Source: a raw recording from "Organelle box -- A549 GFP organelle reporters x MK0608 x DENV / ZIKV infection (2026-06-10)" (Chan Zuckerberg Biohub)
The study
Live A549 human lung adenocarcinoma cells, each well carrying one GFP organelle marker and one mCherry virus reporter, are imaged every 6 h on a spinning-disk confocal, uninfected or infected with dengue or Zika virus, with MK-0608 (an inhibitor of viral genome replication) or its solvent DMSO.

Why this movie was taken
It is one of 16 fields of well D6 (Zika virus, 30 µM MK-0608), part of a set with Zika plus DMSO and uninfected wells with either treatment. Top left: GFP-G3BP1, a stress granule marker (maximum projection, which may miss part of the cell depth). Top right: label-free phase, one plane. Bottom left: mCherry pAL17, a Zika translocation sensor; from general knowledge, such sensors sit in the endoplasmic reticulum and enter the nucleus once cut by the viral protease. Bottom right: merge, GFP green, mCherry magenta. Four frames, at 0, 6, 12 and 18 h after the first; filming began a few hours after virus addition, dose not given. 0.352 µm per pixel. Gamma 0.7, fixed contrast; bright parts can saturate. No bleaching, drift or focus correction; cells can move, divide or detach unseen between frames.

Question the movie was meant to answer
In Zika-exposed cells given MK-0608, do the distributions of G3BP1 and the sensor, or the cells' appearance, change over 18 h, and in which cells?

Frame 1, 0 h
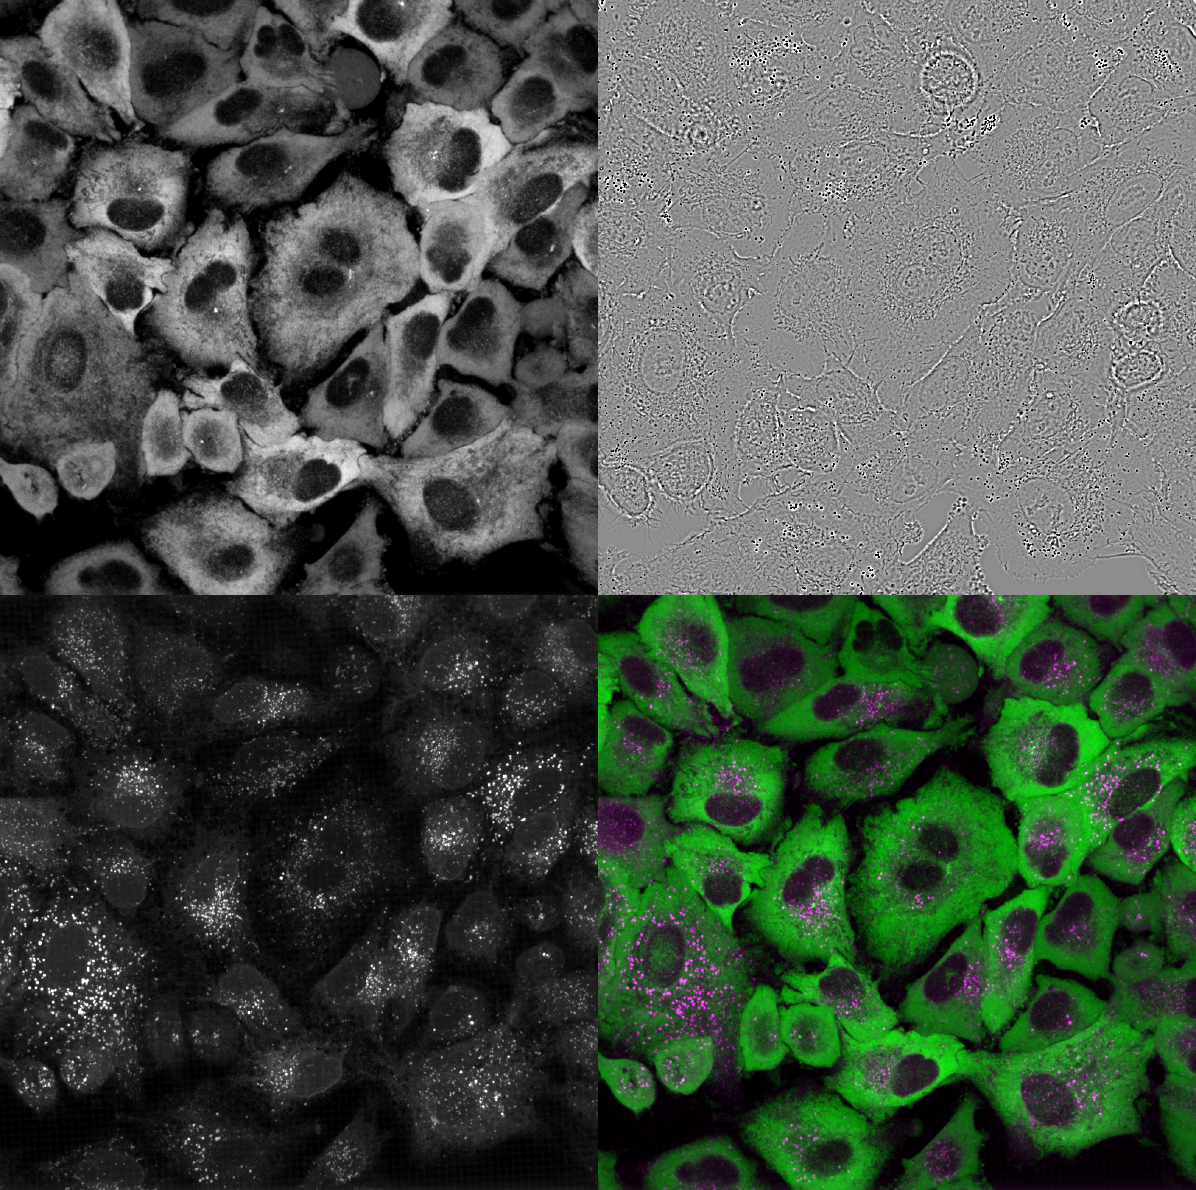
These A549 cells form a nearly confluent epithelial sheet in which Zika virus, if it enters, would translate its RNA genome at the ER into a polyprotein. The viral protease cuts this polyprotein, and replication then multiplies the genome. MK-0608, a nucleoside analogue, should block that amplification, leaving little protease to cut the sensor and send mCherry into the nucleus; in Vero cells 11 µM almost abolished Zika antigen (PMC4862633). G3BP1 reports a second response: when translation initiation stalls, it condenses with untranslated mRNA into stress granules, which flaviviruses including Zika often suppress (PMC6613768).

At this point most cells look unstressed. G3BP1 is spread through the cytoplasm and largely excluded from nuclei; only a few cells carry one or several tiny bright spots, often near the nucleus, too sparse to signal a general stress-granule response. Uninfected cells carry such dots too. One unusually large flat cell retains more G3BP1 in its nucleus than its neighbours, at about 0.8 of its cytoplasmic level.

The sensor is faint and diffuse, with many perinuclear puncta, densest in that same large cell. These are probably mCherry persisting in lysosomes, though no marker confirms it; uninfected cells have them as well, so they do not report infection. No nucleus stands out as strongly filled, so there is no clear sign of cleavage, but this cannot separate drug action from early or absent infection.

Most cells are spread and one is binucleate. The sheet is probably proliferating: one rounded cell has G3BP1 throughout and no visible nucleus, as in mitosis, and three close pairs of small cells with poorly cleared nuclei are probably recent daughters.

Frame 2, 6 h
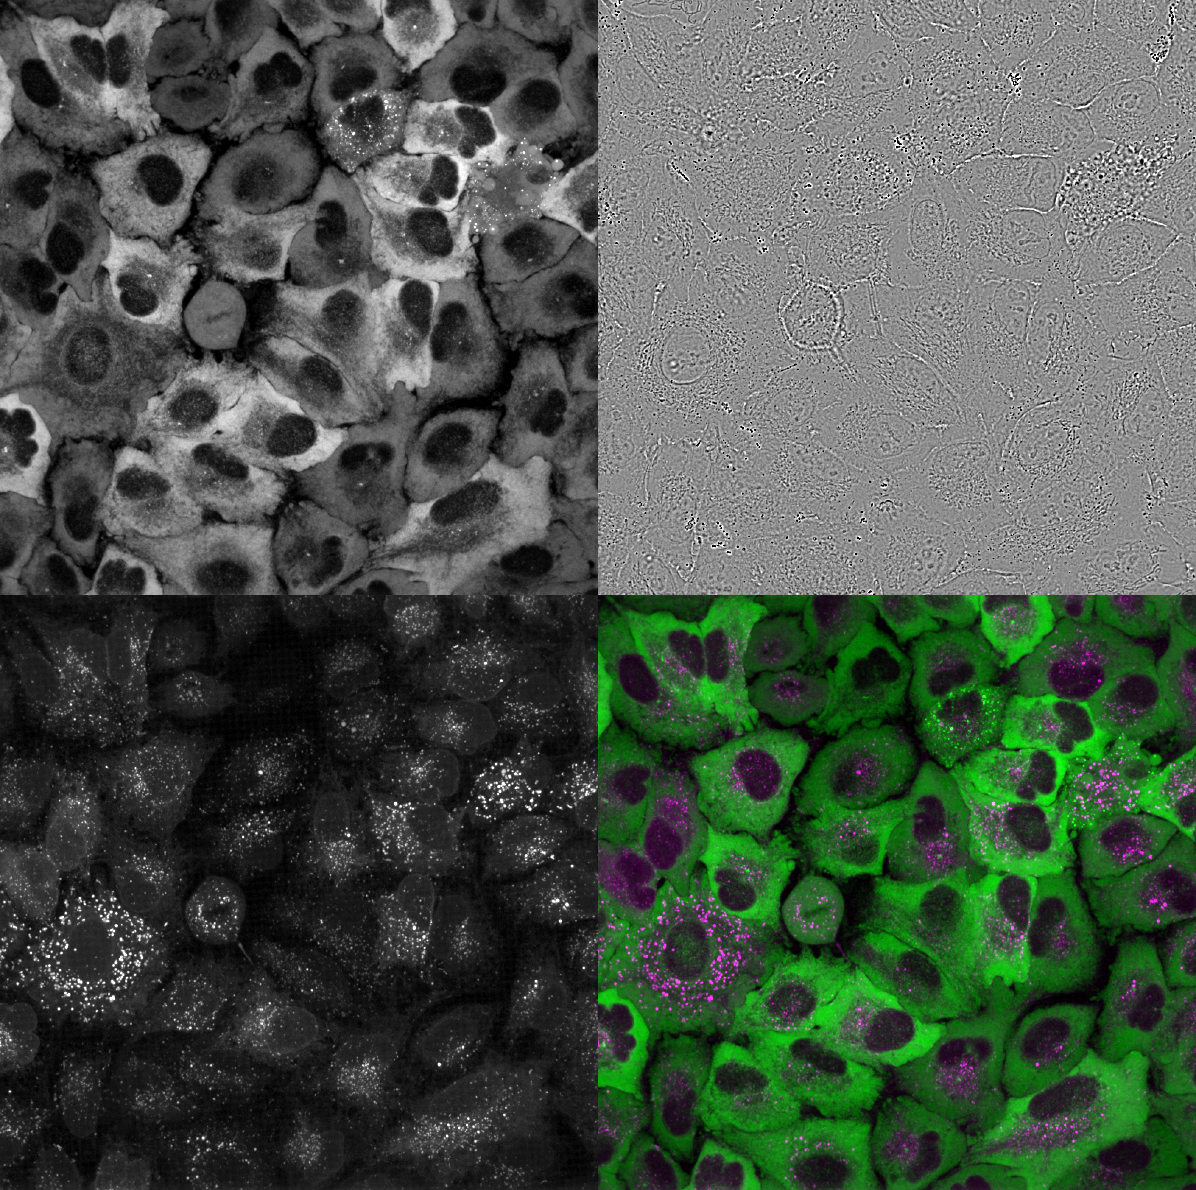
Two cells, nearly 60 µm apart and separated by other cells, have now condensed G3BP1 into many discrete cytoplasmic spots, while almost all the others keep it diffuse. In the spread cell with a clear nucleus, the dozens of spots, mostly well under 1 µm across, do not coincide with the sensor puncta and resemble stress granules, suggesting stalled translation. Viral RNA sensed by PKR could cause this, but so could a virus-independent stress. They could also be RNase L-induced bodies, which contain G3BP1, are smaller and rounder than stress granules, and are what A549 cells make in response to double-stranded RNA (PMC10830107). The other cell is blebbed and coarsely granular in phase, with vacuole-like bodies and bright sensor puncta. At 0 h a well-spread cell with similarly bright puncta stood there, so this is probably the same cell dying, and its G3BP1 spots may be a consequence of injury.

No nucleus is strongly filled with sensor, even in these two cells, so protease activity remains undemonstrated. In the large flat cell the sensor puncta have gathered closer round the nucleus and are slightly coarser, but their total signal has not grown, so this is better read as clustering or fusion than as continued accumulation.

The sheet has closed most of its gaps, from about 10% of the field to about 2%, through spreading, migration or division. One rounded cell is at metaphase, its chromosome plate excluding G3BP1, and two small adjoining cells with matching low G3BP1 and poorly cleared nuclei are probably recent daughters. The treated culture can therefore still enter mitosis.

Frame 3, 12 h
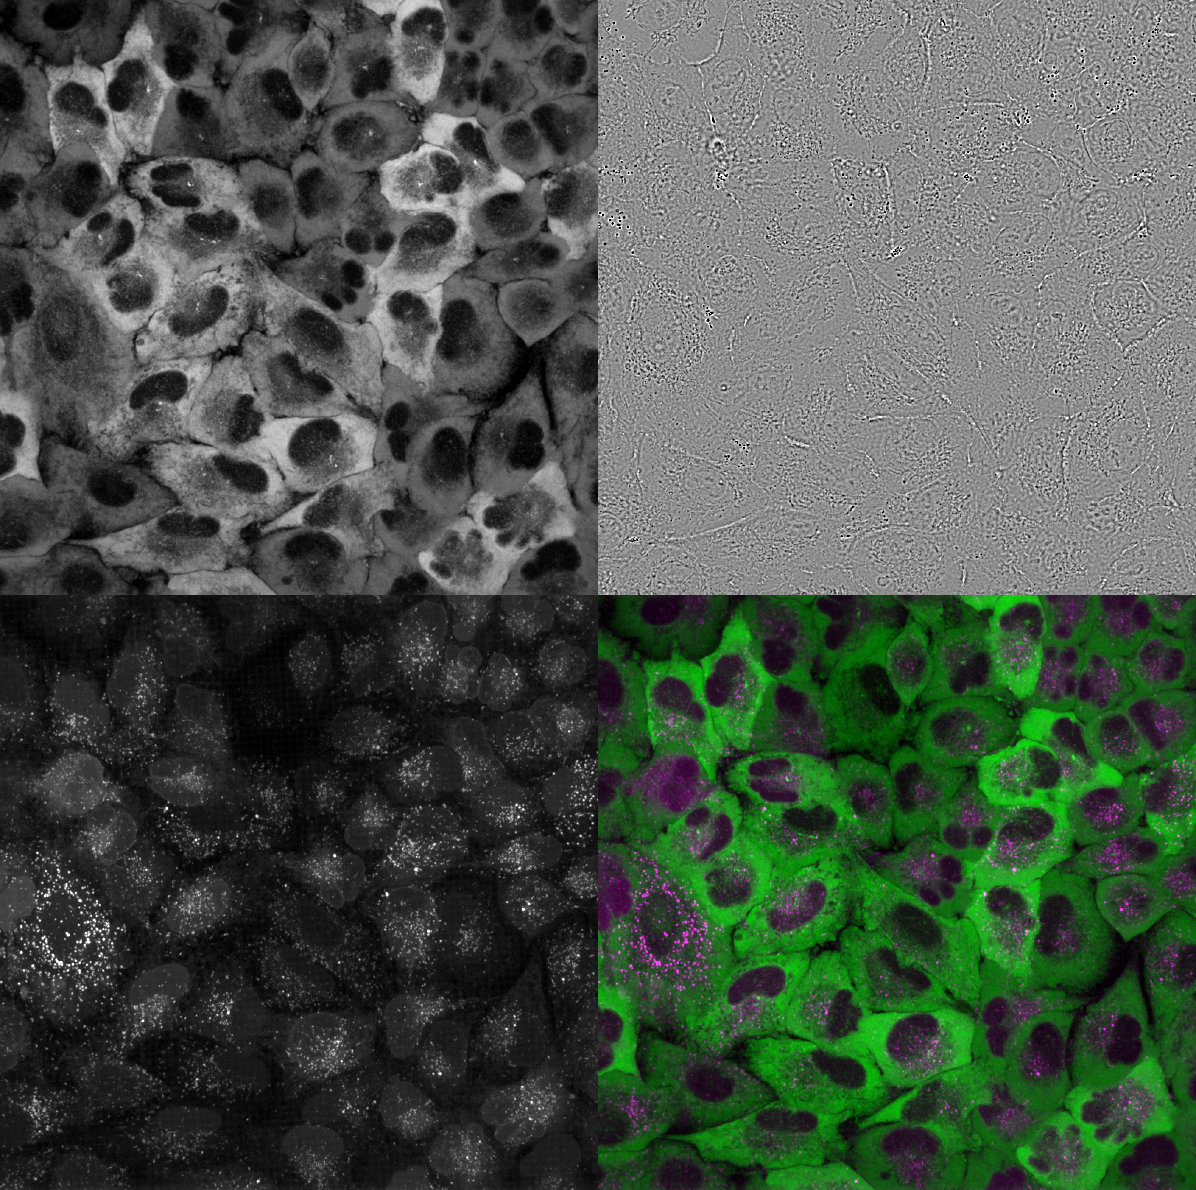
The G3BP1 granule response has not spread. Almost every cell now keeps G3BP1 diffuse, with only one or a few bright perinuclear dots. The spread cell that was spotted at 6 h may have dissolved its granules as translation resumed: a cell in the same place beside two G3BP1-rich neighbours now has it diffuse, but movement prevents confident matching. The blebbed cell is no longer recognisable; it probably died and detached, and the sheet has closed over the site.

Sensor has begun to gather faintly in some nuclei. About 40% of measured nuclei now exceed their cytoplasm at least 1.5-fold, against about 20% at 6 h and in uninfected fields at this time, so low protease activity from incoming or slowly replicating genomes is likely in some, though faint filling also occurs without virus. Strong filling is still rare here, whereas about half the nuclei in a DMSO-treated Zika field are strongly filled by now. Virus able to infect many cells was therefore available in that well, and the difference fits MK-0608 limiting replication, provided both wells received the same dose. The large flat cell retains its puncta, slightly dimmer, and its nuclear G3BP1.

No rounded metaphase cell remains; the cells there are spread and in interphase. Lobed or multiple nuclei are now conspicuous, including two adjacent cells with similarly high G3BP1. These may be sisters from faulty mitosis, or perinuclear organelles could indent nuclei; uninfected fields, with or without MK-0608, contain similar nuclei, so neither virus nor drug is needed.

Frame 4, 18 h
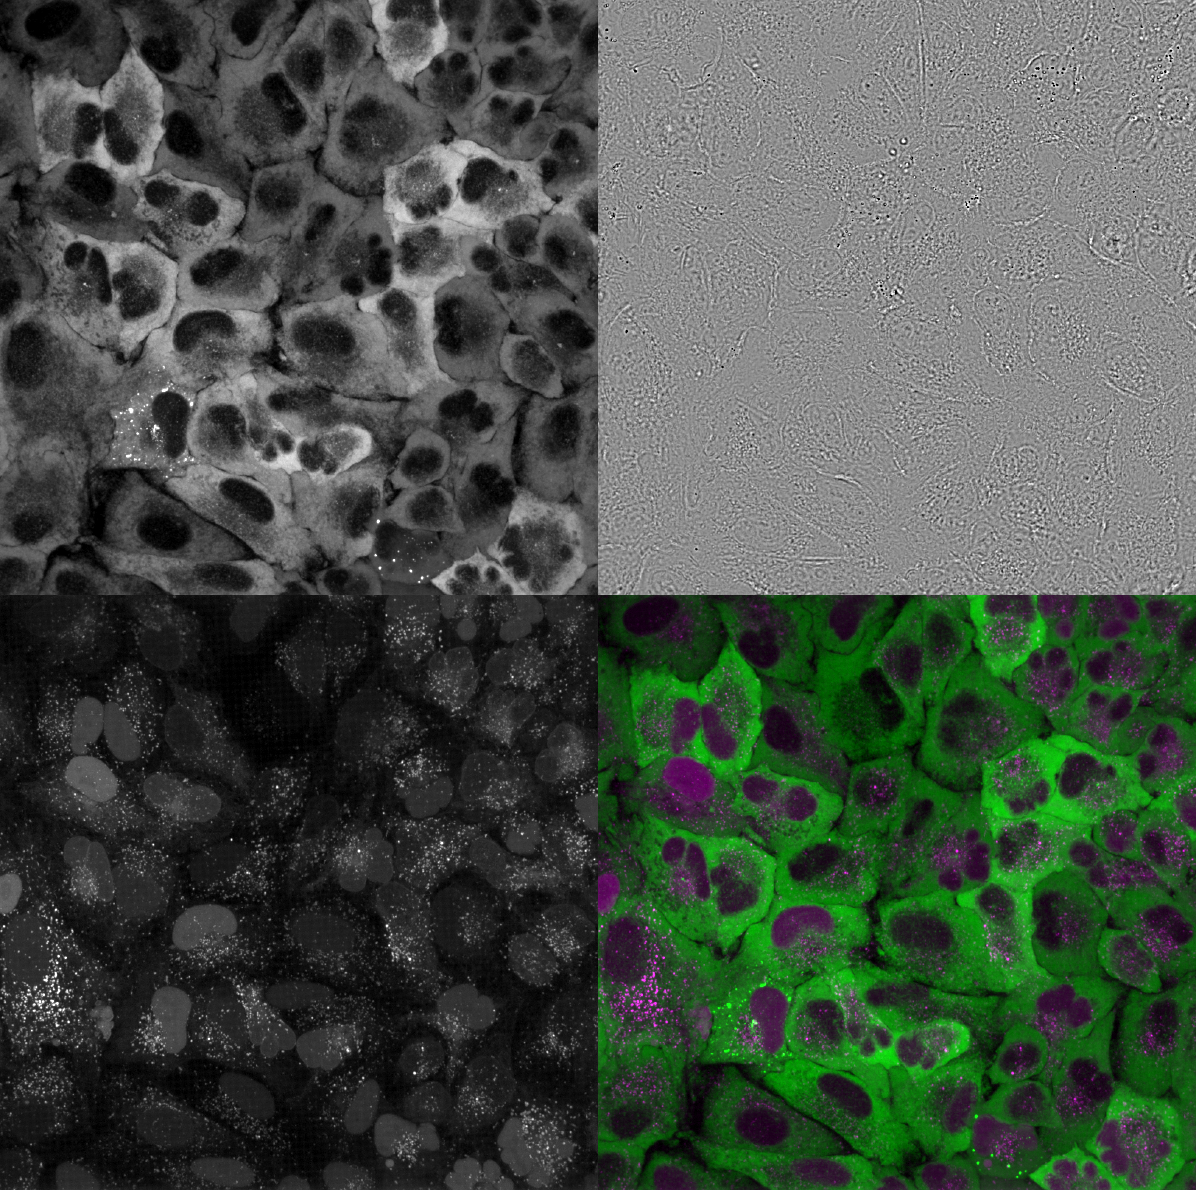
A subset of cells has now moved the sensor into the nucleus, the first clear evidence of viral protease activity here. About 20 of 74 measured nuclei are smoothly filled, well above a dim cytoplasm, against at most one in each uninfected field, so this is redistribution rather than brighter expression alone. They are scattered through the sheet among unfilled neighbours, with the few brightest in one half. Some were probably the faintly filled nuclei at 12 h. MK-0608 may have let some replication through, or incoming genomes may have supplied enough protease. The filled share lies between those of a DMSO-treated Zika field at 6 h (16%) and 12 h (50%), so cleavage here seems to lag by roughly 6 to 12 h.

G3BP1 granules have formed in two other places. One spread, intact cell carries dozens of spots, not coincident with sensor puncta, around a sensor-filled nucleus, suggesting stalled translation or RNase L activity during infection. The second has fewer spots and also a clearly filled nucleus, somewhat less bright. In the DMSO-treated Zika field many cells carry such granules, usually with filled nuclei, while none were seen in the uninfected fields, so infection probably causes them. Most filled nuclei here accompany diffuse G3BP1, so cleavage does not require granules; viral suppression or transient assembly could explain this.

Because filled sensor marks the nucleus itself, it shows that several nuclei are truly bilobed, scalloped or curved around puncta, while a few that G3BP1 made look lobed are smooth ovals under overlying cytoplasm. The sensor puncta have dimmed since 0 h, as they have in uninfected cells, so this is not a viral effect.

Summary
If Zika enters, A549 cells translate its genome at the ER. The viral protease then frees the sensor's mCherry to enter the nucleus, while MK-0608 should block genome amplification. G3BP1 condenses into stress granules when translation initiation stalls; in A549 cells it also enters RNase L-induced bodies in response to double-stranded RNA (PMC10830107), which this movie cannot tell apart.

At 0 h, G3BP1 was mainly diffuse and cytoplasmic, and the sensor appeared as perinuclear puncta without strongly filled nuclei. By 6 h, two separate cells carried many G3BP1 spots, one spread and one blebbed and probably dying; a third, elsewhere, was in metaphase. The sheet had closed most of its gaps. At 12 h, G3BP1 was diffuse again almost everywhere, more nuclei held faint, smooth sensor signal, and lobed nuclear outlines were conspicuous. At 18 h, about 20 of 74 measured nuclei, scattered through the field, were clearly filled with sensor, showing protease activity. Two cells had G3BP1 granules, both with filled nuclei. Most cells stayed spread in a continuous sheet, with no widespread death.

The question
Largely answered for this field. The sensor changes distribution in a minority of cells: nuclear signal is faint at 12 h and clear at 18 h (about 28% of measured nuclei; 20% in a second field of the well). G3BP1 condenses in two cells at 6 h and in two others, elsewhere, at 18 h; most cells never show more than a few dots. Granules and nuclear sensor coincide in both 18 h cells but in neither 6 h cell, and most filled nuclei lack granules. The sheet has largely closed by 6 h.

The other wells help interpret this. Three uninfected fields, two with MK-0608 and one with DMSO, show neither a rise in strongly filled nuclei nor granule-rich cells, so nuclear sensor is very probably virus-dependent and the granules probably are. In one DMSO-treated Zika field half the nuclei are strongly filled by 12 h, many cells then carry granules, and gaps and debris appear by 18 h. MK-0608 therefore seems to delay and reduce infection rather than abolish it, but there is one well per condition and the virus dose is not given. Lobed nuclei and fading sensor puncta also occur without virus. The phase image is softer by 18 h, so fine changes in appearance could be missed.

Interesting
1. Cleavage breaks through in some cells but not their neighbours, despite MK-0608. The filled nuclei are scattered, with the few brightest in one half of the field. More incoming genomes, less active drug or earlier entry could explain this; the pattern is visible, the cause is not. Mapping nuclear sensor across all 16 fields, with viral RNA and NS3 staining, would test it.

2. Many nuclei at 12 and 18 h curve around pockets containing G3BP1 and sensor puncta, and filled sensor confirms that several are truly lobed. Uninfected fields have similar nuclei, so crowded organelles or faulty division in these cells are likelier causes than virus or drug. Viral ER converging beside the nucleus (seen with Zika in PMC10754076) might add to it. Z-stacks with DNA, lamin and ER markers, compared across all four conditions, would separate these.

3. The large flat cell has nearly as much G3BP1 in its nucleus as in its cytoplasm from 0 to 12 h (0.75 to 0.8), but only about 0.2 at 18 h. This might reflect altered nuclear transport, or merely shape, overlap or a mistaken match; confidence is low. Frequent z-stacks and nuclear export inhibition would test it.

